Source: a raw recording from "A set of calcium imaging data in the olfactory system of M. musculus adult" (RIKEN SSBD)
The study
In vivo two-photon GCaMP imaging of the adult mouse olfactory system, from sensory neurons to mitral/tufted cells, comparing activity during nasal airflow (natural breathing, artificial sniffing or continuous flow) and during odors at several dilutions.

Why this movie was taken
It is one trial of an acetophenone and guaiacol concentration series, here acetophenone 1:900 (read from the file label). The mouse is tracheotomized, with artificial sniffing, one cycle per 0.6 s (inferred). GCaMP3 reports calcium in mitral/tufted cells, probably their dendrites in glomeruli (inferred). Both panels show the same 509 x 24 µm strip, 0.66 µm per pixel, enlarged 3x. Top: gray fluorescence, fixed contrast, lightly smoothed. Bottom: dF/F against the mean of 48-53 s, with 4 µm blur: black no change, red +30%, yellow +80%, white +150% or more, blue -25%, cyan -50%. The 207 frames, 0.106 s apart, are each the mean of 3 scans and cover 48.0 to 69.8 s of a 73 s recording. Stimulus times are not recorded; odor onset at about 55 s is inferred from other trials, and its end is unknown. There is no motion or bleaching correction, and the detector offset is not subtracted.

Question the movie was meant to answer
Does mitral/tufted calcium change around this odor presentation, where along the strip, in which direction, and with what timing relative to the sniff cycle?

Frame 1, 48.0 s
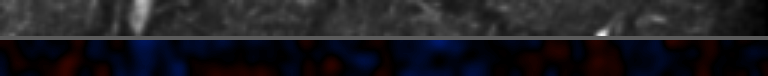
The strip crosses the glomerular layer of the olfactory bulb, probably through the apical dendritic tufts of mitral and tufted cells. In a glomerulus, sensory axons that express one odorant receptor release glutamate onto these tufts. Local periglomerular and short-axon cells, together with granule cells deeper in the bulb, can restrain them. GCaMP3 reports the calcium that enters during synaptic drive and spiking, but it smooths fast spiking and decays over hundreds of milliseconds.

In this tracheotomized mouse, artificial sniffs should draw air over the epithelium every 0.6 s. Airflow alone can excite sensory neurons, so the bulb may already carry a sniff rhythm before acetophenone arrives. The odor could then add excitation in some glomeruli, suppress others or shift their timing within the sniff.

For now the tissue is at its pre-odor baseline. Resting fluorescence shows dim, textured neuropil with a few brighter processes or cell bodies, which may mean more indicator or higher resting calcium. Calcium departs only weakly from the mean, in small scattered patches of both signs, with no glomerulus-sized domain active. Because this moment belongs to the reference period, small values are expected; the patches could be photon noise, slight motion or sniff-phase fluctuation, and one frame cannot separate these.

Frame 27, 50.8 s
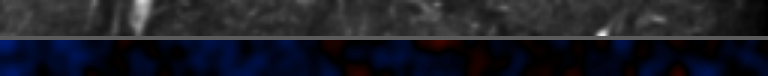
The bulb is still in its pre-odor state, but its resting signal beats in a coordinated way. GCaMP3 fluorescence averaged over the first half rises and falls by about 5% around its mean every 0.6 s: lows come near 48.4, 49.1, 49.6, 50.2 and 50.8 s, with a rise between each pair. The broad dip near 50.2 s and the one at 50.8 s are therefore separate troughs, not one slow decline. Photon noise alone would not make such broad patches move together.

This steady period matches the artificial sniff, so airflow is the likely cause. Rhythmic air movement can by itself drive sensory neurons, partly by mechanosensation [PMC7378796]; their glutamate would then depolarize mitral/tufted tufts in many glomeruli. The beat is not everywhere: neuropil between the middle and the small bright process hardly moves (under 1%), perhaps because its receptors respond less to airflow. Small axial brain movement remains possible, although the bright processes hold their place and such patchiness fits it poorly. The swings reverse each time, so no lasting activation or suppression has begun.

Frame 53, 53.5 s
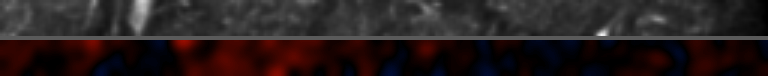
The bulb remains in its pre-odor rhythm, and a sniff-locked origin is now well supported. GCaMP3 fluorescence in the first half peaks near 51.2, 51.7, 52.3, 52.9 and 53.5 s and falls below its mean between each pair, so every cycle from 51 s on lasts about 0.6 s. That is what brief airflow-driven bursts of sensory glutamate should give if calcium clears before the next sniff.

The drive is distributed by domain, not simply by half. Neuropil at the near end and in the first half swings by about 5-6% around the mean, and tufts beyond the small bright process, toward the far end, by about 4%, peaking perhaps 0.05 s later. Between them the middle swings by only 2-3% and the stretch just before the small bright process by less than 1%. Glomeruli probably differ in how strongly airflow excites their sensory neurons. The large bright process joins only weakly. This patchiness argues against a global change in illumination, though slight axial motion is still possible. At 53.5 s the rise only matches that at 51.7 s, so nothing suggests an odor response yet.

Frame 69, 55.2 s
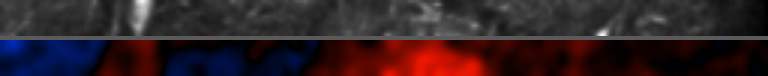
Mitral/tufted tufts just past the middle of the strip are abruptly excited, probably the first response to acetophenone. The weak airflow rhythm continues until about 54.7 s, with lows near 53.8 and 54.3 s and rises between. GCaMP3 fluorescence in this domain is still slightly below baseline at 54.9 s, but by 55.2 s it is roughly 30% above, exceeding every earlier swing. The active core, some 70 µm wide with weaker flanks, fits one or two glomeruli whose sensory neurons bind the odorant. Their glutamate probably depolarizes the tufts, admitting calcium. The neuropil brightens while its neighbouring processes stay in place, which makes motion an unlikely cause.

The same domain dipped at 54.7 and 54.9 s while neuropil elsewhere was at or above baseline; this could be early inhibition or just fluctuation. The first part of the strip is now low where its rhythm would predict a rise, perhaps through lateral inhibition, but one small dip cannot establish that.

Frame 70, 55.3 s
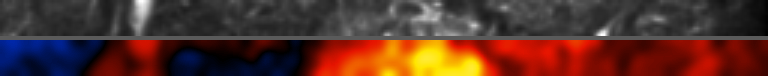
The excitation in the mid-strip tufts is growing steeply and calcium is now rising beyond them, which makes an odor response much more likely than a large airflow swing. In about 0.1 s, GCaMP3 fluorescence in the core climbs from roughly 30% to about 80% above baseline, as expected if sensory neurons are firing together and their glutamate drives mitral/tufted spiking. The flank toward the first half of the strip reaches about 30-50% and then stops sharply, probably at a glomerular border.

On the other side, neuropil as far as the strip's end rises almost together to around 15-30%. These may be glomeruli with weaker or slightly later acetophenone input; out-of-focus fluorescence could add to the signal near the core, but less plausibly far away.

Much of the first half stays slightly below baseline. Its deficit is not deepening, so lateral inhibition remains possible but untested against its sniff rhythm. The bright processes hold their positions, so motion does not explain this pattern.

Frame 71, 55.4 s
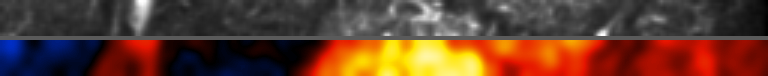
Mitral/tufted excitation is still building and is sorting into domains of different strength. In the core, calcium climbs to about 90-115% above baseline, and the strongly active stretch roughly doubles to about 90 µm as its weaker flank catches up. This suggests that sensory input is still recruiting tufts or raising their firing, though GCaMP3's slow rise may contribute.

Just beyond the core, neuropil rises from about 25% to 40-50%. It has its own local peak, separated from the core by a dimmer gap, so these tufts probably receive their own, weaker input instead of merely adding out-of-focus core signal. Farther along, calcium stays near 15-30%, so the response is not spreading evenly.

In the first half, neuropil around the large bright process keeps climbing, to about 15%. The near end stays 7-9% low and the neuropil between that process and the core only reaches baseline, although both should now be at the crest of their airflow beat, 0.6 s after the last. A plain sniff-phase fluctuation would have raised them, so a loss of airflow drive or early lateral inhibition is more likely, but one missed beat is thin evidence.

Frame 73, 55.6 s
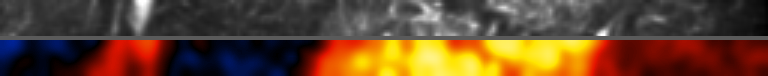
A second group of mitral/tufted tufts, beside the core, is now strongly excited about 0.2 s after it. Calcium there doubles from about 40% to 75-95% above baseline, while the core levels off near 85-100%. The later domain spans about 75 µm and ends abruptly near the small bright process, as expected at a glomerular border. Its sensory neurons probably respond with a longer latency, or inhibition delays these tufts. Low sensitivity explains the delay poorly: in other trials of this mouse the same domain peaks at about 130% and follows the core in the same way at every acetophenone dilution from 1:100 to 1:8100.

Beyond that border, calcium falls from about 15-30% to 10-20%. Because it falls while its neighbour brightens, scattered light is a poor explanation for its earlier rise; a brief, sniff-phased input that is already ending fits better.

In the first half, the narrow domain around the large bright process climbs to roughly 20-30%. It barely joined the airflow rhythm, so this is probably odor-driven too. The shallow deficits on either side persist without clearly deepening, so lateral inhibition remains unproven.

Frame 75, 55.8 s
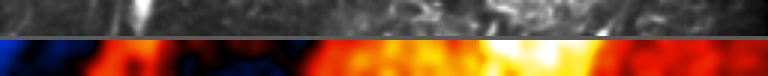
The two excited groups of mitral/tufted tufts are now out of step. Calcium in the core slips from about 85% to 65% above baseline, while in the later domain it climbs from about 75% to 115%, locally near 150%, so the later domain now has the stronger response. Indicator saturation or bleaching would not explain one group falling while its neighbour rises.

Toward the strip's far end, calcium first falls to about 12%, then jumps to nearly 30% at 55.8 s. This comes about 0.5 s after its first rise, close to one sniff cycle, which supports brief, sniff-phased input and suggests that the next sniff has just arrived. The core keeps falling as that sniff excites other tufts, so a simple pause between sniffs does not explain its decline; receptor adaptation or local inhibition is more likely.

The domain around the large bright process reaches about 30-40%. Between it and the core, calcium edges just above baseline, a smaller beat than before the odor. The near end stays about 5% low on average, locally 15% or more, again failing to make the rise its airflow rhythm predicts. The deficit has not deepened beyond that at 55.3 s; a missing beat is the clearer sign that airflow drive there may be suppressed.

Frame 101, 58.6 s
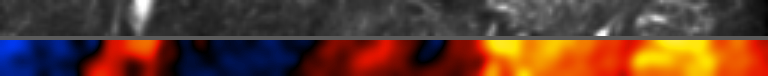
The odor response has become a train of sniff-locked pulses whose balance shifts between groups of mitral/tufted tufts. In the far domain, about 55 µm wide, calcium jumps every 0.6 s: peaks climb from about 50% above baseline at 55.9 s to 80% at 56.6 s and 90-95% by 57.7 s, and between sniffs it falls by 20-35 points. Each sniff probably delivers a packet of odor-driven sensory glutamate, and calcium that has not cleared adds to the next pulse. This supports brief, sniff-phased input that also builds over cycles.

The second domain beats at the same rate but declines steadily, its peaks falling from about 130% at 56.5 s to 100% at 57.6 s and 85-90% at 58.2 s. The core drops below 25% by 56.8 s and keeps only a small beat; one patch that was near 80% dips just below baseline at 58.6 s. Because the far domain rises while the others fall, odor offset cannot explain their decline. Receptor adaptation or inhibition within the bulb could; in other work, repeated odor reduced mitral/tufted output while sensory input stayed stable [PMC8474650].

The domain around the large bright process stays near 25-35%. The near end sits about 8-10% low, locally 20%, and its 0.6 s beat has almost vanished, while the rest of the first half keeps a reduced beat. Slow baseline drift would not remove a beat, which strengthens the case for local suppression or lost airflow drive.

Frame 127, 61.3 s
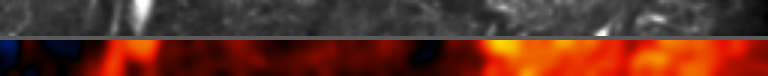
The mitral/tufted response continues as sniff-locked pulses, and the newest pulse is abruptly weaker, so odor drive is probably ending. From 58.9 to 60.8 s, calcium in the far domain peaks at about 90-97% above baseline on every 0.6 s cycle, while the second domain's peaks fall gradually from about 80% to 65%, as adaptation or inhibition would produce. The next sniff then lifts the second domain only to about 50% and leaves the far domain near 45%, half its previous peak. Slow adaptation would not halve the far domain in one cycle. The former core subsides to about 7%, while the domain at the large bright process still holds near 25-30%.

The near-end deficit lasts until 60.9 s, at about 10% on average and locally 20%, then lifts to baseline by 61.2-61.3 s, as the rest of the first half makes its largest beat since the odor began. The return of a beat to tufts that lacked one, in the same cycle that odor pulses shrink, suggests that suppression is relaxing. Other trials of this mouse show the same lift at the same time, so bleaching or a chance focus shift is unlikely. A single cycle still cannot fix the moment of odor offset.

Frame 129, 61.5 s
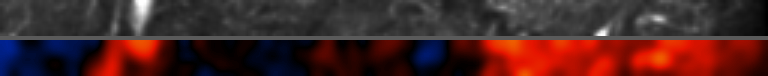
The mitral/tufted tufts are in the falling phase of a sniff, with calcium clearing after a weak pulse. Over 0.2 s, GCaMP3 signal falls steadily almost everywhere: in the second domain from about 45% above baseline to 30%, and in the far domain from about 45% to 25%. The former core loses its last few percent and sits near baseline.

This fall comes in the same phase as the pre-odor swings, and it includes poorly odor-responsive neuropil in the first half, so the fall itself does not mark odor offset. The far domain's level does: during the response it never sank below about 50% between sniffs, and it is now at half that, which suggests that the last sniff carried little odor. A slight focus shift could add to the fall, though the bright processes stay in place.

The near end slips back to about 5% below baseline, the depth of an ordinary pre-odor trough and only half its deficit during the response. Its tufts are probably beating with airflow again, which fits relaxing suppression. The domain at the large bright process falls to about 20%, so its drive may be ending too.

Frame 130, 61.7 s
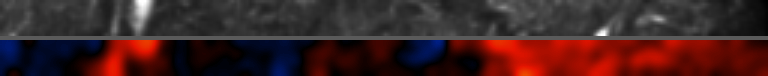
Calcium is still clearing from the far mitral/tufted domain, as expected if its sensory input has paused or ended and little new calcium is entering the tufts. In about 0.2 s, GCaMP3 signal there falls from roughly 35% to 15% above baseline, and to about 10% at the strip's end. The second domain declines more gently, to 20-25%, so its tufts may still receive some drive, or its calcium may clear more slowly.

Neuropil in the first half has stopped falling as a whole: the near-end deficit eases slightly while other patches dip. On the 0.6 s cycle, this is near the airflow trough. The far domain is now far below every between-sniff level of the odor response, so its continued fall probably reflects lost odor drive as well as rhythm. The bright processes hold their positions. Whether these domains rebound with the next sniff will help separate a lull from odor offset.

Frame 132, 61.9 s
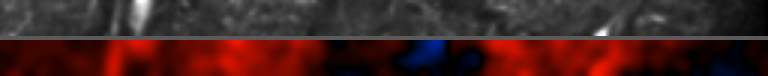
Mitral/tufted tufts in the first half are abruptly excited while the odor-driven far domain keeps quieting, so the two halves are now moving in opposite directions. Between the large bright process and the middle, calcium goes from about baseline to 7% above at 61.8 s, then about 17% at 61.9 s, locally 25-28%, across roughly 90 µm. The near-end deficit reverses to a rise of about 7%.

This neuropil carried the pre-odor rhythm, and the timing falls on its high phase, a whole number of 0.6 s cycles after the last pre-odor peak, so the next sniff has probably arrived. The rise is about twice the earlier airflow peaks; release from lateral inhibition or an odor-offset response could have enlarged it. The bright processes hold their places, though slight axial motion remains possible.

The far domain does not rebound: it falls to about 5%, with a patch dipping below baseline, while the second domain eases to about 17%. The far domain beat with the sniffs before the odor, so a sniff that now excites the first half but not these tufts favors the end of odor delivery, perhaps with inhibition, over a lull; their peak may come slightly later in the cycle.

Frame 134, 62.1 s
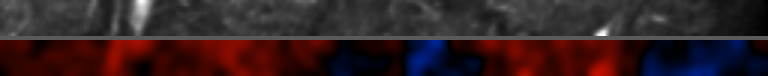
The far mitral/tufted domain has fallen through baseline without answering the last sniff, so its odor drive has probably ended or been overridden by inhibition. Over 0.2 s, calcium there goes from about 5% above baseline to about 4% below it, locally 12%. That depth alone is no more than a pre-odor sniff trough, because this domain beat by about 4% around its mean then. The telling sign is the missing rise: the sniff that peaks in the first half at 61.9 s brings no upturn here. Post-excitatory inhibition from periglomerular cells, or less ongoing firing in the tufts, could produce that; slight axial motion remains possible, since this end is dim, though the bright processes stay put.

The first half's excitation is already fading, from about 17% to 10%, as expected of a brief sniff-driven pulse rather than a sustained offset response. The far domain shows no late rebound as that pulse passes, further favoring the end of odor delivery over a lull. The second domain eases to about 10%, strongest near the small bright process, while the former core's below-baseline patch persists at about 7%, locally 13%, consistent with similar after-suppression.

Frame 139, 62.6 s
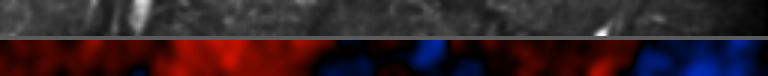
Mitral/tufted tufts in the first half complete another full beat, so airflow is probably still driving them at the sniff rate. Calcium there clears to about 3-4% above baseline by 62.2-62.3 s, climbs in about 0.2 s to about 20%, locally 30%, at 62.5 s, then eases. This peak follows the one at 61.9 s by about 0.6 s, over much the same 100 µm between the large bright process and the middle, and the near end beats with it, to about 9%. The repeat weakens a single odor-offset burst as the cause. These peaks are two to three times those before the odor, so release from inhibition, or a rise in excitability, may enlarge the beats.

The odor-excited domains do not follow. The far domain stays 6-9% below baseline through the whole cycle, locally 15%, although it beat with airflow before the odor; that is consistent with lasting after-suppression or reduced tonic firing, and a focus shift remains possible. The former core's patch stays low too. The second domain fades to about 5%, brightest at the small process, and the large process's domain is almost back to baseline, strengthening the case that odor drive is over.

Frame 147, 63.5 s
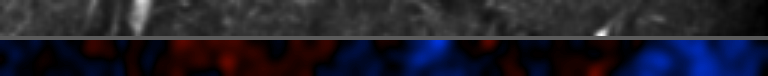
Mitral/tufted tufts in the first half beat a third time, strengthening the case for sniff-driven airflow input after the odor. Calcium sinks to about 3-8% above baseline by 62.8-62.9 s, climbs to about 22% at 63.1 s, 0.6 s after the last peak, and clears to about 4% by 63.5 s. This beat is at least as high as the two before, so an odor-offset rebound that decays quickly explains it poorly; recovery from lateral inhibition or adaptation could sustain or enlarge it. Each beat ends at the same border near the middle, probably a glomerular edge, and is strongest at one small spot, near 40%, perhaps a well-driven dendrite or cell body.

The near end keeps beating with it, peaking near 11% and returning to baseline, close to its swing before the odor, so its suppression during the odor was reversible.

The far domain stays 7-11% below baseline across the cycle, locally 15-20%, with only a faint rise at the sniff peak, and the former core's patch also stays low. The second domain settles close to baseline. Lasting inhibition or reduced tonic firing could hold the low domains down; a small focus shift remains possible.

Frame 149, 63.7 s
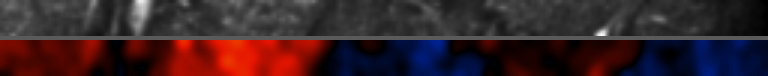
Mitral/tufted tufts in the first half are driven by a fourth beat, again 0.6 s after the last, so this rhythm is now very probably locked to the artificial sniffs. In 0.2 s, calcium climbs from about 4% above baseline to 13% and then 24%, locally near 40%, over the same 100 µm or so, ending at the same border near the middle. Fast entry followed by slower clearance is what brief bursts of sensory glutamate should produce.

The successive peaks have grown from about 17% at 61.9 s to 21%, 22% and now 24%. That favors recovery from odor-evoked inhibition or adaptation over a fading offset response, although the last steps are small. The near end joins in, at about 11%.

The far domain's deficit eases from about 11% to 5% with the beat, so these tufts again show a sniff response. The former core's patch barely changes and the second domain gains only a few percent. The second domain hardly followed airflow before the odor either, but the core patch did, so its weak beat now points to lasting inhibition or lost excitability rather than to sensory neurons that ignore airflow.

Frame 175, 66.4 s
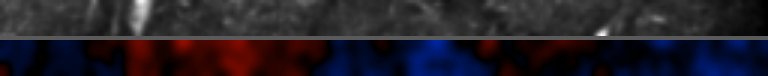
Airflow keeps driving mitral/tufted tufts in the first half at the sniff rate, and their beats have stopped growing. Calcium there peaks near 25% above baseline at 64.3 and 64.9 s, 23% at 65.5 s and 27% at 66.1 s, falling to about 6-8% between sniffs, with 35-40% at the brightest spot. No cycle is missed, and the peaks now vary by only a few percent, so the recovery from inhibition or adaptation that the earlier growth suggested has levelled off. The beats remain about three times as high above baseline as those before the odor.

The far domain may be starting to recover. Its deficit is about 10% in the troughs at 64.1 and 64.6 s, but it reaches baseline at the 66.1-66.2 s peak and is only about 4% low at 66.4 s, a sniff phase matching 64.6 s. That is expected if after-suppression is wearing off and tonic firing is returning. The former core's patch stays about 9% low, locally 15%, so recovery is not uniform; a small focus shift could contribute, although the bright processes hold their places.

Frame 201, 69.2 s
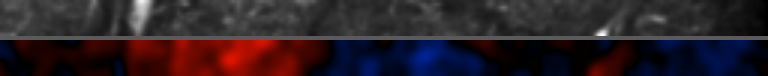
Airflow keeps driving mitral/tufted tufts in the first half at the sniff rate, without further growth. Calcium there peaks at 21-22% above baseline on each cycle from 66.6 to 68.5 s and at about 18% near 69.1 s, falling to about 5% between sniffs. Sensory input or tuft excitability may ease slightly, but the last difference is within the beat-to-beat spread. The near end swings in step, and so, more weakly, does the slender process by the small bright one, perhaps a dendrite with modest airflow drive.

The far domain's recovery is partial. Three cycles after 66.4 s, its deficit has deepened again from about 4% to 9%, so tonic calcium has not returned. Its beat has: calcium rises from about 8-10% low in the troughs to 3-4% low at each peak, a swing larger than just after the odor and approaching that before it. Sensory drive or tuft excitability may thus be recovering while tonic firing stays reduced. The former core's patch stays about 10% low, with little beat. Lasting inhibition could explain this; uniform bleaching is unlikely while the first half still peaks this high, but local focus drift remains possible.

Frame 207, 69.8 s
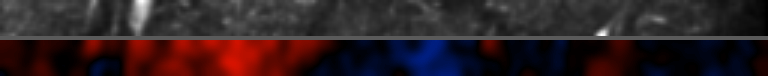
Mitral/tufted tufts in the first half complete one more full airflow beat. Calcium clears to about 3% above baseline by 69.4 s, climbs within 0.3 s to about 22%, locally 40%, at 69.7 s, and is easing by 69.8 s. This peak falls ten 0.6 s cycles after the one near 63.7 s, so the drive has probably stayed locked to the artificial sniffs, with a sharp rise as sensory glutamate arrives. The near end swings in step, from about 8% below baseline to 8% above.

The far domain makes its largest beat since the odor, from about 9% below baseline at the trough to just above baseline at the peak. That continues the slow return of its airflow response, and the swing now matches those before the odor: after-suppression may be relaxing enough for airflow to drive these tufts normally, though one cycle is thin evidence and the trough is still low. The former core's patch stays about 10% low, locally 15%, with little beat, so lasting inhibition, lower tonic firing or a local focus shift there remains unresolved.

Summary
In olfactory bulb glomeruli, sensory axons excite mitral/tufted tufts with glutamate, and local interneurons can restrain them. Before the odor (48-54.8 s), GCaMP3 calcium beat every 0.6 s by about 4-6% around its mean at the near end, in the first half and in the far domain, probably with sniff-driven airflow. At 55.2 s the mid-strip core was excited, averaging about 90% above baseline by 55.4 s. An adjoining domain rose about 0.3 s later and peaked near 130% at 56.5 s. A far domain built up in sniff-locked pulses to 90-97% from 57.7 s, while the core and then the second domain declined, probably through adaptation or inhibition. The domain at the large bright process held near 25-35%. The near end sat about 10% low and lost its beat, and the rest of the first half kept a reduced one. Far-domain pulses halved at 61.3 s, probably at odor offset. First-half tufts then beat every 0.6 s to about 17-27% (locally 40%) until the end. The far domain undershot by 7-11% and slowly regained its beat; a patch of the former core stayed about 10% low.

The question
Largely answered. Calcium rises from the middle to the far end and at the large bright process, beginning at 55.2 s. Decreases are weaker: the near end during the response, then the far domain and a core patch from about 62 s. The 0.6 s rhythm (fitted period 0.60 s) runs through the whole movie without losing phase: pre-odor, during the odor in the second and far domains (peaks about every 0.6 s from 55.9 to 60.8 s), and afterward in the first half. The far domain peaks about 0.05-0.08 s later in the cycle than the first half. Absolute sniff phase cannot be given without an airflow record, and stimulus timing is inferred. Other trials of this mouse repeat the main pattern, but without a blank trial they cannot show which parts need acetophenone, nor fully exclude focus drift behind the small decreases.

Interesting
1. Airflow beats in the first half shrank during the odor (fitted amplitude from about 5% to 3%) and grew to about 9% afterward, on a raised mean level. All four other trials examined, including guaiacol, show the same shrinkage and growth. Lateral inhibition followed by release could explain this, as could altered airflow or sensory input. I am confident of the change, not of its cause. Run blank trials, and image sensory axons together with the tufts.

2. Neighbouring domains scale differently with concentration. From 1:100 to 1:8100 acetophenone, the far domain's mean response falls from about 130% to 40%, but the core transient and second domain barely change; both also respond to guaiacol. They may be near saturation, normalized by inhibition, or driven by something common to every trial, such as a flow change or contaminant. Confidence in the contrast is high, in its cause low. Test weaker dilutions and an odorless valve switch, then glutamate imaging and local GABA receptor block.

3. Formerly excited tufts fell about 10% below baseline for seconds, and the far domain regained its airflow beat while the core patch did not. This could reflect lasting inhibition or reduced tonic firing. Confidence is moderate for the undershoot, which recurs in most trials examined, and low for its mechanism. Repeat with a calcium-insensitive reference fluorophore to exclude focus shift, and record spikes.

